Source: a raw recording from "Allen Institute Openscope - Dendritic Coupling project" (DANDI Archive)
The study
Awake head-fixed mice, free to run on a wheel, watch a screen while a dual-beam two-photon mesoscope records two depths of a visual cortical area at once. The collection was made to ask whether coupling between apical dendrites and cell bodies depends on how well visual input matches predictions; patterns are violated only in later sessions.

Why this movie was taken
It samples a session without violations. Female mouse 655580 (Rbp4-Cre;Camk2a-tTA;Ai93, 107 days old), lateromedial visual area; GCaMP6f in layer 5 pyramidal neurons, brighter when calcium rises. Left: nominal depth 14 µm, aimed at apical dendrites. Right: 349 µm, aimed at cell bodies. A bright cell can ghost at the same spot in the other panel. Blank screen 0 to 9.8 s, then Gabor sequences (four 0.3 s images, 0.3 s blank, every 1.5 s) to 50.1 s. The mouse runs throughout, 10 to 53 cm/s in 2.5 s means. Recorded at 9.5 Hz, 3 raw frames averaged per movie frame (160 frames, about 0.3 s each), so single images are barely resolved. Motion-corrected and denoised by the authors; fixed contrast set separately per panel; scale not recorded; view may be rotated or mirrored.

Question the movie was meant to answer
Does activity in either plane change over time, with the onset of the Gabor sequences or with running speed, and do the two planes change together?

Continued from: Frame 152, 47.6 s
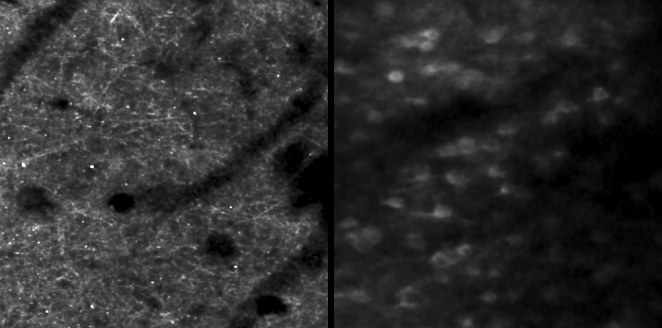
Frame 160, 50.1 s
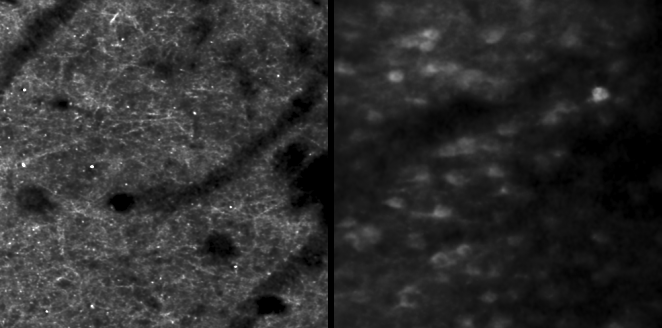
A few more layer 5 neurons fire briefly while the tufts stay quiet. A soma at the far end of the vessel-like zone, dim through 49.2 s, jumps to near its peak at 49.5 s, holds at 49.8 s and is partly cleared by 50.1 s, while its neighbours barely change. This is probably a spike burst, about 0.7 s into the sequence begun at 48.8 s; one event cannot tie it to a particular Gabor. An edge soma flashes at 47.9 s and is gone by 48.5 s, when a cluster member flares, and another edge soma flashes at 49.5 s. The round soma keeps clearing calcium, and no tuft branch rises with these cells.

Across the recording, both planes show sparse, brief, cell-specific events before and during the Gabors. No field-wide change marks their onset: deep-plane activity is similar on the blank screen and during most Gabor sequences. The exception is about 35 to 42 s, when roughly three times as many cells are active per frame and both planes brighten together. The mouse was then running at 42 to 52 cm/s, but similar speeds earlier brought no such rise, and across 2.5 s means speed and deep-plane activity are only weakly related. A few coincidences, most clearly at 1.9 to 3.5 s and 33.4 s, allow soma–tuft coupling, but many strong bursts lacked a visible tuft partner, and unmatched anatomy leaves coupling untested.

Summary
Layer 5 pyramidal neurons receive basal and perisomatic input near the soma and feedback in the apical tuft; in other work, backpropagating and dendritic calcium spikes link the two. Here both compartments showed sparse, brief GCaMP6f transients on stable tissue. Before Gabors, individual somata fired (near-ceiling burst at 3.8 s) and tuft segments lit at 1.9, 3.5 and 8.8 s. During Gabors, activity passed between cells. One cluster soma crept up from about 7.6 s, peaked near 22 s, declined slowly, burst again by 32.2 and near 36.3 s, and was near its starting brightness by the end. A neuron beside the vessel-like zone flared at 2.2, 16.4, 17.3, 27.7 and 29.6 s; later flares nearby came from other cells. An isolated round soma burst near 36.6, 38.1 and 39.4 s, then cleared slowly. Multi-segment tuft events came around 18.3, 21.1, 33.4, 34.0, 39.1, 42.6 and 45.4 s. From about 35 to 42 s roughly three times as many somata as usual were active per frame, several jumping together at 35.9 s. The final fields resemble the first.

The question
Partly. Activity changes over time in both planes, mostly as cell-specific events. Gabor onset at 9.8 s brings no general rise: the cluster soma was already brightening, and deep-plane activity on the blank screen matches that in most Gabor sequences. Nor do flares lock to onsets; the 27.7 s flare began before one. The broad rise at 35 to 42 s is the one shared shift. It came with running at 42 to 52 cm/s after a slower stretch, but comparable speeds at 5 to 10 s and 12.5 to 15 s brought none, and speed and deep-plane activity are only weakly related across 2.5 s means. The mouse never stopped, so this tests speed, not running against rest. The planes sometimes change together (a tuft group with the third soma at 1.9 and 3.5 s; 21.1 s; 33.4 to 33.7 s). Yet the 21.1 s soma burst as strongly at 30.6 s without its tuft pieces, strong bursts often lack tuft partners (3.8, 38.1, 49.5 s), and a tuft event lacks a clear somatic one (45.4 s). In primary visual cortex almost all tuft events appeared in the soma while about 40% of somatic events failed to reach the tuft, regardless of locomotion (PMC6974354); bursts without tuft partners fit that, and tufts without somata may belong to cells out of view. Bright somata also ghost into the tuft plane, and background brightness of the planes fluctuates together, so diffuse co-variation is not evidence of coupling. Without traced anatomy, coupling is neither shown nor excluded.

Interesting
1. The cluster soma's signal took about 4 s to halve after its 22 s peak, but 1 s or less after its bursts at 32.5 and 36.3 s. The same cell can clear faster, so continued firing or an unusually large load around 22 s is likelier than fixed slow clearance. I am confident of the difference, though saturation hides the peak. Simultaneous electrical recording with unsaturated imaging would separate these.

2. The round soma burst at a similar phase of three consecutive sequences (36.6 to 39.4 s), then stopped. All three fell within the 35 to 42 s spell of raised activity, so a passing state is a real alternative to transient visual responsiveness, an internal rhythm or chance. Confidence in phase preference is low. Many repeats, with shuffled onsets and jittered intervals, would test it.

3. A tuft branch and a separate segment beside vessels lit together before and after Gabor onset (8.8, 11.7, 14.8, 26.2 s), but the segment also lit alone at 20.2 s and the branch at 30.6 s. They may share a parent cell with some branch-level independence, or only an input. Confidence is moderate that they co-activate, low that they share a cell. Correlating traces over the full session, then tracing sparsely labelled cells in a volume stack, would test it.

